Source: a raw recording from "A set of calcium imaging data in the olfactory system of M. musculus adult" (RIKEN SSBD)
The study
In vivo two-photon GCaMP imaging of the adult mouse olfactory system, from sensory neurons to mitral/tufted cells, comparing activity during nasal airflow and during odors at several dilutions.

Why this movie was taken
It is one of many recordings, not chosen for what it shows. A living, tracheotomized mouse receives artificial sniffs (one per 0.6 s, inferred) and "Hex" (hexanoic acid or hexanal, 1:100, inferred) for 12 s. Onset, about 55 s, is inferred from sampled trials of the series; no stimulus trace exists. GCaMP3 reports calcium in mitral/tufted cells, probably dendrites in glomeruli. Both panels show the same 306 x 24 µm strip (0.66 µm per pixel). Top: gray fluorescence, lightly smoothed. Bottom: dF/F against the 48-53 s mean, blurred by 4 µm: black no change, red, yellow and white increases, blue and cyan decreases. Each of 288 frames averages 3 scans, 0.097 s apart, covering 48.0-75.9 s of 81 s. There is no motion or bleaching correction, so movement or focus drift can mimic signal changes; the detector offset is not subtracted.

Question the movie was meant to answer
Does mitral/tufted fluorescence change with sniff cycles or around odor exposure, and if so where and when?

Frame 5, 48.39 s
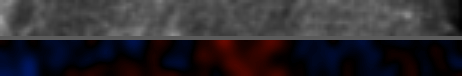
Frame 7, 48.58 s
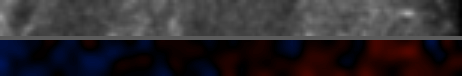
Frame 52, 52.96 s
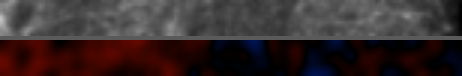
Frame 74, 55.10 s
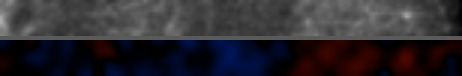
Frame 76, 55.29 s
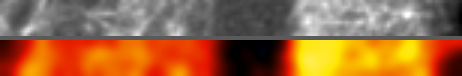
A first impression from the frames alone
Neighbouring territories keep a fixed order within every sniff, before and during Hex. Seen: averaged over cycles, the nearer glomerulus leads the farther by about 0.06-0.07 s and the zone lags the nearer by about 0.14-0.16 s. My notes record the same order in four trials and in the pre-odor airflow rhythm. Established: glomeruli can respond at characteristic sniff phases that depend on odor and receptor. Inference: an order shared by airflow and odor points to a feature of the glomerulus or its sensory neurons' location in the nose, instead of odor affinity alone. The lag is near the 0.097 s sampling, so amplitude, indicator kinetics and waveform shape could bias it.

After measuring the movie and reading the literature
Odor pulls neighbouring smell territories out of step
In all four recordings of one spot in one mouse's smell center, three neighbouring patches brightened in the same order during every stretch of sniffs of one odor, but in plain air the spacing was smaller and the order of the two bright patches could not be shown to be their own.

The test that matters most went against the finding. The claim needs R to lead L in plain air as well as in odor. Averaged over whole territories, R leads L by 14-48 ms in air (11/12 windows). But when the air rhythm is split into a part that follows L's odor-responsive fine structure and a smooth part, the structured part is in step with R: pooled -11 ms for L against -17 ms for R's own structure, with no trial above 5 ms. The same split in odor recovers 66 ms, so it can see a lag. The smooth part declines from a strong rhythm at the left edge, and probably gave L its apparent delay. A caution applies: axial movement could also make structured light pulse in step, and cannot be measured here.

Other tests the claim needs could not be run: another odor, dilution, sniff rate, flow direction or animal, unaveraged scans with a sniff trace, and real deconvolution. Nasal location and receptor affinity are therefore untested.

What stands is the order in odor. R rises first, L 65-70 ms later, and the dim zone between them 154-158 ms after R, in 24/24 three-cycle windows of 4/4 trials. Troughs, peaks and the first odor breath agree in order. Lag is flat within bright territories and steps at borders, and the middle zone is last, so this is not a wave across the strip. R before Z also holds in air (12/12 windows before odor, 14/16 after), but at 57-103 ms before odor; L before Z falls to 9/16 after odor. The spacing is not fixed: Z gains 68 ms with odor (SD 10, n=4).

Could processing have made this? The frames are three-scan averages of a 28 s excerpt, gamma-coded and lightly smoothed, with up to 0.6% saturated pixels in L or R at odor onset. Injected lags are recovered without bias and shuffled trials lose the order. Row timing differs by about 7-21 ms but is shared by L and R. Decay differences can add at most about 30-40 ms at plausible values. So processing is unlikely to produce the odor order; blur and out-of-focus spread probably do shape the order in air.

The nearest paper opened, PMC6768483, reports latency order in sensory input that appears with odor but not in clean air. Glomerulus-specific onsets are known too, and the probable source, Iwata et al. 2017, which I could not open, concerns phase coding. New here are only values from one field.

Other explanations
1. Reader's view, one order shared by air and odor from glomerulus or nasal location: about 15% in full. Against: a check (R-L in step in air), spacing changes, L/Z order 9/16 after odor. For: whole-territory signs in 4/4 trials and R before Z in air.
2. Scan time or sampling: 3% for the odor order. Expected line time about 3 ms; rows differ by about 7-21 ms from top to bottom, in the direction of scanning, and L and R share rows (inference). Injection is unbiased.
3. Indicator kinetics alone: 10%. First-order decay can add at most 42 ms at R tau 0.2 s, 29 ms at 0.3 s. R's tau fit failed in 2 of 4 trials and was 0.65-0.71 s in the others, not shorter than L (0.33-0.47 s). A slower or nonlinear rise in Z is not excluded; no deconvolution was done.
4. Movement: 3% for the odor order (lateral 0.02-0.11 µm against about 20% signals); material for the air rhythm (0.06-0.15 µm against 4-6%); axial movement unmeasured.
5. Spread of edge or out-of-focus light sets L's average air phase: about 60%.
6. Z later through polysynaptic or lateral drive, neuropil, or a later glomerulus: open, cause untested.

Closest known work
PMC6768483 (opened): nearest opened. Sensory input to glomeruli shows orderly latencies with odor that are absent in clean-air breathing. Same: timing order emerges with odor. Differs: sensory axons across the bulb, here M/T (inferred) signals in three neighbouring territories under artificial sniffing.
PMC6397951 (opened): onsets of juxtaglomerular cells spread over about 150 ms across glomeruli, narrow within one. Same scale; other cells, no air rhythm order.
PMC7378796 (opened): sniff-locked glomerular and M/T calcium with preferred phases; passages read do not compare neighbours in air and odor.
PMC6597857 (opened): M/T latencies vary beyond sensory input; clean-air responses too rare to compare latency.
PMC13116878 (opened): glomerulus-specific basal activity partly driven by airflow; no phase match in the search.
Iwata et al. 2017: not opened.
Left as new: only the four-trial values for this field and the separation of L's air rhythm into two parts.

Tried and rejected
E subtraction at fixed weights gave unstable far-L phases, so a fine-structure fit was added. Its post-odor values are noisy (pooled L -15, R -15 ms; several shuffle p above 0.03) and not used. My first draft said R keeps its air phase. Recheck: odor-minus-pre for R is 23, -6, 4, 24 ms, L 40, 43, 20, 51, Z 77, 53, 79, 95; but with air itself drifting (post-minus-pre R 21, -24, 14, 21 ms) a stable R is not shown, and L odor-minus-post is only 33, 30, 7, 7 ms. That claim is dropped. E during odor was rejected as a clock (rhythm falls from 13% to about 2%). E half-rises at odor onset are confounded by its ongoing rhythm. Z's lag also shrank within odor, 149-200 ms early to 139-154 ms late.

